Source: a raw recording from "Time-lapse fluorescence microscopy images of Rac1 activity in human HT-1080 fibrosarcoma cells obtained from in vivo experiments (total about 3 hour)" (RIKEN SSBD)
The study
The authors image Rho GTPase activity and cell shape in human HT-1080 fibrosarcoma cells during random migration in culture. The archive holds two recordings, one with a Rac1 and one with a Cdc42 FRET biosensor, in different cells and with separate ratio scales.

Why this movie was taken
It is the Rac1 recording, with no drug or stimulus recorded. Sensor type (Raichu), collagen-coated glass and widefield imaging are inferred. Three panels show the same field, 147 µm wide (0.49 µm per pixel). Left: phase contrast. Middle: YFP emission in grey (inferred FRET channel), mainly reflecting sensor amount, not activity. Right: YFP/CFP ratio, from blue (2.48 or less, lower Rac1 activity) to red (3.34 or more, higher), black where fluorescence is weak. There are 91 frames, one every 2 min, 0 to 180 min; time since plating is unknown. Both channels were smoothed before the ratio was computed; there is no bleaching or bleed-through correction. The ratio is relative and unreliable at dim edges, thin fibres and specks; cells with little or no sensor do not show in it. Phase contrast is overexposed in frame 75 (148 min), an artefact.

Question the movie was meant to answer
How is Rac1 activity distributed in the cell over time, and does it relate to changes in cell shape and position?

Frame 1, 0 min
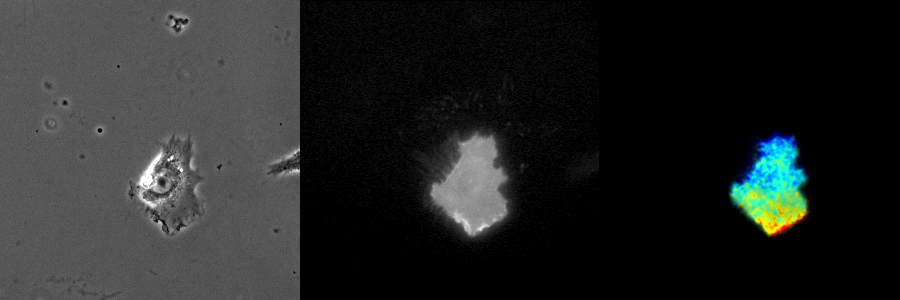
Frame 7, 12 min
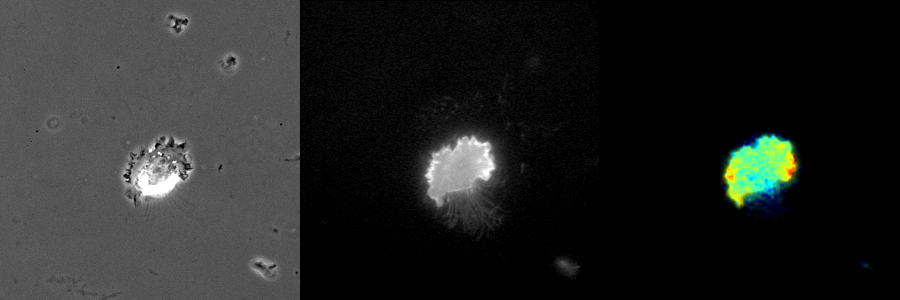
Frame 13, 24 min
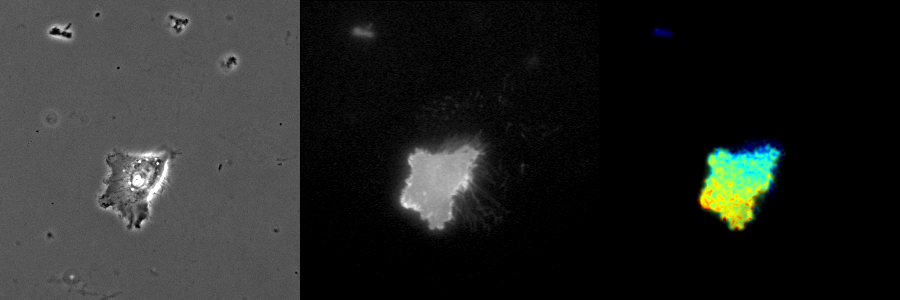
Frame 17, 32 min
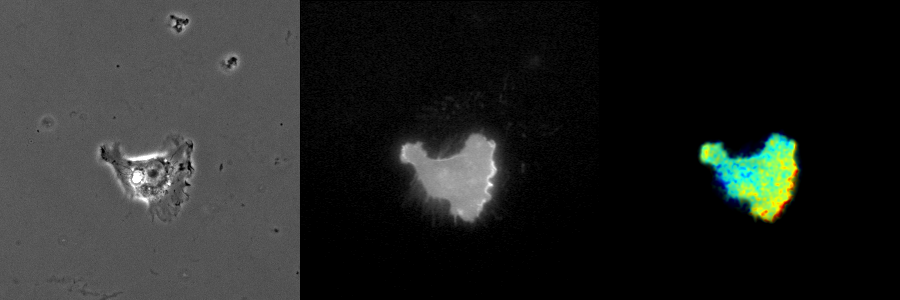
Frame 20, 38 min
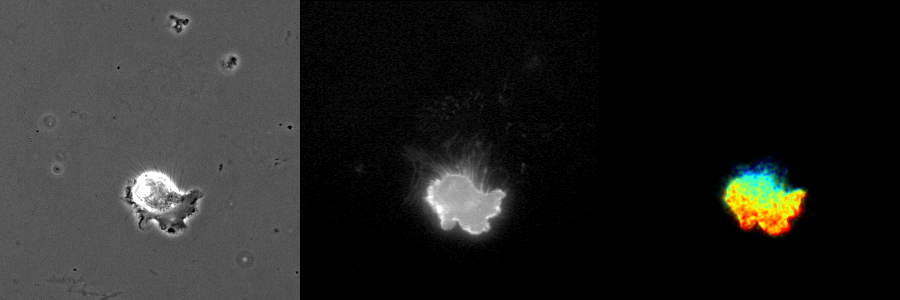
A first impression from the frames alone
Strong Rac1 peaks favour the lower end while upper fronts usually stay weak. Seen in frames: broad peaks recur at the lower end (0-4, 24, 36-40, 50-56, 72-76, 92-104, 144-146 and 164-180 min). Upper fronts usually reach only low-to-intermediate ratio even when broad and ruffled (66, 108, 122, 128-132, 150, 164-168 and 180 min). The gradient does invert at about 10 and 60-62 min, so a fixed optical gradient cannot explain everything. Inference: this is either a real persistent bias, such as internal asymmetry, substrate history or an external cue, or uneven illumination or background between the CFP and YFP channels. An optical bias would contaminate any activity-motion statistic in this record.

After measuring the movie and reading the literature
Lower-end Rac1 bias is mostly tied to the field
In this one cell, the end nearer the bottom of the picture looks richer in active Rac1 mainly because the measured ratio rises from top to bottom of the field, probably through uneven imaging, while a separate Rac1 signal still follows the direction the cell moves.

The tests that would settle the cause (flat-field images, raw CFP, a dead sensor, a second cell, a rotated dish) were unavailable. Everything below concerns one cell.

A crawling cell should place active Rac1 where it pushes forward. Here Rac1 seems to favour the end nearer the bottom of the picture. Measurement confirms it: the lower tip exceeds the upper by 0.149 ratio units on average, in 90% of 91 frames, with no comparable left-right bias. When upward and downward edges advance in the same frame, the downward one is higher in 96% of 75 frames.

Motion explains part. The contrast tracks vertical velocity (r = 0.81), which accounts for inversions near 10 and 60 min, but an offset of 0.151 remains at zero velocity.

Does that offset belong to the cell or the field? The cell's centre moves 92 px vertically, so the two can be compared. The ratio rises 0.0020 per px with position in the field and hardly at all with position in the cell. This holds in 6 of 6 fits that each omit a sixth of the movie, and the whole-cell mean ratio varies with height in the expected direction in 12 of 12 vertical runs. A simulated cell-fixed gradient was correctly recognised. Subtracting 0.0020 per px leaves a tip bias of 0.014 and keeps the link to motion (r = 0.82).

Several results are less tidy. The first half of the movie allows a small cell-fixed share. A correction learned in the second half removes the first-half bias (0.131 to 0.009), but the reverse removes only about half (0.168 to 0.073). Corrected downward edges remain 0.019 higher. One drifting fluorescent object reads lower high in the field, but its two low positions are in the wrong order and it is dim, so it is weak evidence.

Shading that differs between CFP and YFP is the simplest cause: the slope is similar in dim and bright pixels and at all depths, unlike a background error or misregistration. A real stage-fixed cue would fit the cell data equally well. I put an optical or processing cause at 80%, not proven.

The record mentions no flat-field correction, and the source paper could not be read. Shading correction is a known step, and a shade-like bias has been reported in a Cdc42 sensor. The motion-linked Rac1 signal is also known in these cells. What is left is a caution: absolute comparisons between upper and lower fronts in this movie need correction, while the coupling between Rac1 gradient and cell motion survives it.

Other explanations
1. Stable internal asymmetry as main cause (about 8%): predicts a cell-frame gradient; whole-movie term near zero and the simulation shows it would be found. The first half allows a minor share.
2. Real stage-fixed cue, e.g. substrate or chemical gradient (about 10%): fits the cell data as well as shading; only the weak drifting-object evidence argues against it. None is recorded.
3. Additive background mismatch: minor contributor at most; slope grows slightly in dim pixels, far less than a purely additive error requires. Residual YFP background is higher at the top, which alone would act in the opposite direction; CFP background is unknown.
4. Misregistration: apparent shifts about 0.10 and 0.04 px; slope unchanged more than 12 px inside the cell.
5. Motion alone: rejected; +0.151 at zero vertical velocity, net movement slightly upward.
6. Colour-scale saturation: under 0.5% of cell pixels at each end.

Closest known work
PMC8418531 (opened at passages), nearest: lists shade correction per wavelength among ratio-imaging steps and reports 'a shade-like bias from the bottom-left to the top-right sides of the cell' in Cdc42 biosensor data. Same: a directional non-biological ratio bias. Differs: theirs mostly affects pixels outside or at the edge; here it runs through the interior. Left as new: only its size and direction in this recording.
PMC4669460 and PMC2573959 (opened at passages): Raichu sensors in randomly migrating HT-1080; protrusion precedes Rac1 activity. Same: motion-linked Rac1. Differs: passages read report no field-fixed bias.
PMC6240110 (abstract only): Rac1 gradients defining front and back, a real cell-frame case.

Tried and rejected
Velocity-only explanation; sub-pixel registration error; purely additive background; saturation; chance alignment of height and mean ratio, 81 circular shifts; area, brightness, trend, velocity and speed in the frame-mean model, slope stayed 0.0020; lagged velocity. Horizontal field slope not distinguishable from zero. Most other specks too dim or clipped to serve as probes.
Could the processing have produced it? Yes: a ratio of two background-subtracted channels with no recorded flat-field correction can create such a gradient. Gaussian smoothing (1.2 px) and the fixed colour scale cannot make one of this length; no time averaging was applied.

